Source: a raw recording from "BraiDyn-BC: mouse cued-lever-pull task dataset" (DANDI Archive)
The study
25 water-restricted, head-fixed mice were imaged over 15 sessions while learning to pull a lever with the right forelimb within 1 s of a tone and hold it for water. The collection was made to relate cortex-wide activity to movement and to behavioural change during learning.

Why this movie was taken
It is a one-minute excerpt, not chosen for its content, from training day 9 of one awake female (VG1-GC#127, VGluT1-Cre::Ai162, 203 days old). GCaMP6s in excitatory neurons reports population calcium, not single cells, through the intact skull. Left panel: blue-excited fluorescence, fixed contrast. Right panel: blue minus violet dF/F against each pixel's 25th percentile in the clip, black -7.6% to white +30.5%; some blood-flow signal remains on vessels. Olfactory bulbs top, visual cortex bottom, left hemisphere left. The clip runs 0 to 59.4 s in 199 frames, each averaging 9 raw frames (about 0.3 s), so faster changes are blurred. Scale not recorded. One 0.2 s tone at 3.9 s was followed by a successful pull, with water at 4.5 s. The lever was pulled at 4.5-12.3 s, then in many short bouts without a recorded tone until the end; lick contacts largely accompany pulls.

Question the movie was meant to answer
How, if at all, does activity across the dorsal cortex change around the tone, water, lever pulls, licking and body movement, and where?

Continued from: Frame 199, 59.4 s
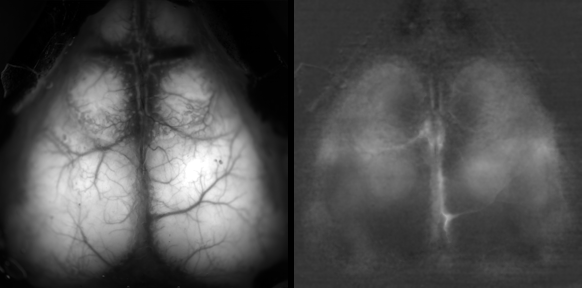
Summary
The excitatory neurons of the mouse dorsal cortex work as linked regional populations, coordinated across hemispheres by callosal, thalamic and neuromodulatory pathways known from other work. GCaMP6s reports their pooled calcium. Over this minute they alternated between broad activation, regional patterns and quiet. A pre-tone lull (about 2.7 s) gave way to broad activation at 3.6 s, which collapsed by 4.2 s. A wider activation filled both hemispheres by 5.4 s, during the pull and after water, then contracted into sensorimotor areas.

Later, the pattern followed the recorded pull and lick bouts. Parietal, probably limb and trunk, cortex rose on both sides in each bout, outlasted it briefly and fell below reference in the gaps (19.2, 24.3, 34.5, 41.4, 46.2, 53.1 and 57.9 s). In 2 s averages it followed the load sensor (r = 0.72 left, 0.76 right). Frontal motor and lateral, probably whisker or face, areas instead surged around bout starts (21.6, 24.9-25.2, 34.8, 39.0 and 55.2 s), with limb cortex lagging. Visual cortex often followed its own course. The sinus brightened with nearly every bout and most with licks, a movement-linked vessel signal; the cortical surges came with little implied violet change and no measurable image shift, so they are probably neuronal.

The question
The movie answers this largely for movement and hardly for the tone. Broad bilateral activation at 5.4 s, then parietal and lateral activity through the pull, fits combined movement, licking and reward. Across the clip, limb cortex tracked body movement and pulls; when pulls continued without licks (29-31 s), limb and visual cortex stayed active while frontal cortex was quiet. Anterolateral frontal, probably mouth, cortex rose with most lick bouts. No selective left forelimb signal appeared. The broad rise at 3.6 s precedes the recorded tone; a right posterolateral spot at 3.9-4.2 s is only a weak candidate for a tone response, and other tones in this mouse gave no consistent match. Reward cannot be separated from licking, pulls and licks largely coincide, and there was one tone.

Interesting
1. Frontal and lateral areas surged together five times at 20-30%, each within about 0.2 s of a recorded lick or pull onset, but most bouts began without one; in two other sessions of this mouse six of seven similar surges did the same. This could be a whisker or face network opening a movement bout: whisker motor neurons fire before whisking (PMC5196025), and brief whisks accompany body twitches (PMC13326863). The timing is well supported; the cause is a guess. Large, brief, bilateral anterolateral events also occur as epileptiform activity in some GCaMP6 lines (PMC5604087). Face video and frontal field-potential recording would separate these.

2. Visual cortex sometimes separated from sensorimotor cortex, and left from right (r = 0.57, against 0.87-0.97 for the other paired areas): a left focus persisted in the 19.2 s lull, and the right stayed active as the left fell at 33.9-34.5 s. This could reflect eye-specific input or internal drive. I am moderately sure it is neuronal. Recording in darkness with eye tracking would distinguish these.

3. The olfactory bulbs brightened after movement bouts ended, on average about 0.9 s later (17.7, 37.5, 41.1, 45.0 s), in 10 of 11 bouts; two other sessions showed the same tendency more weakly. Their implied violet signal stayed nearly flat, so blood flow is an unlikely cause. Resumed sniffing after licking is a guess. Nasal airflow recording would test it.

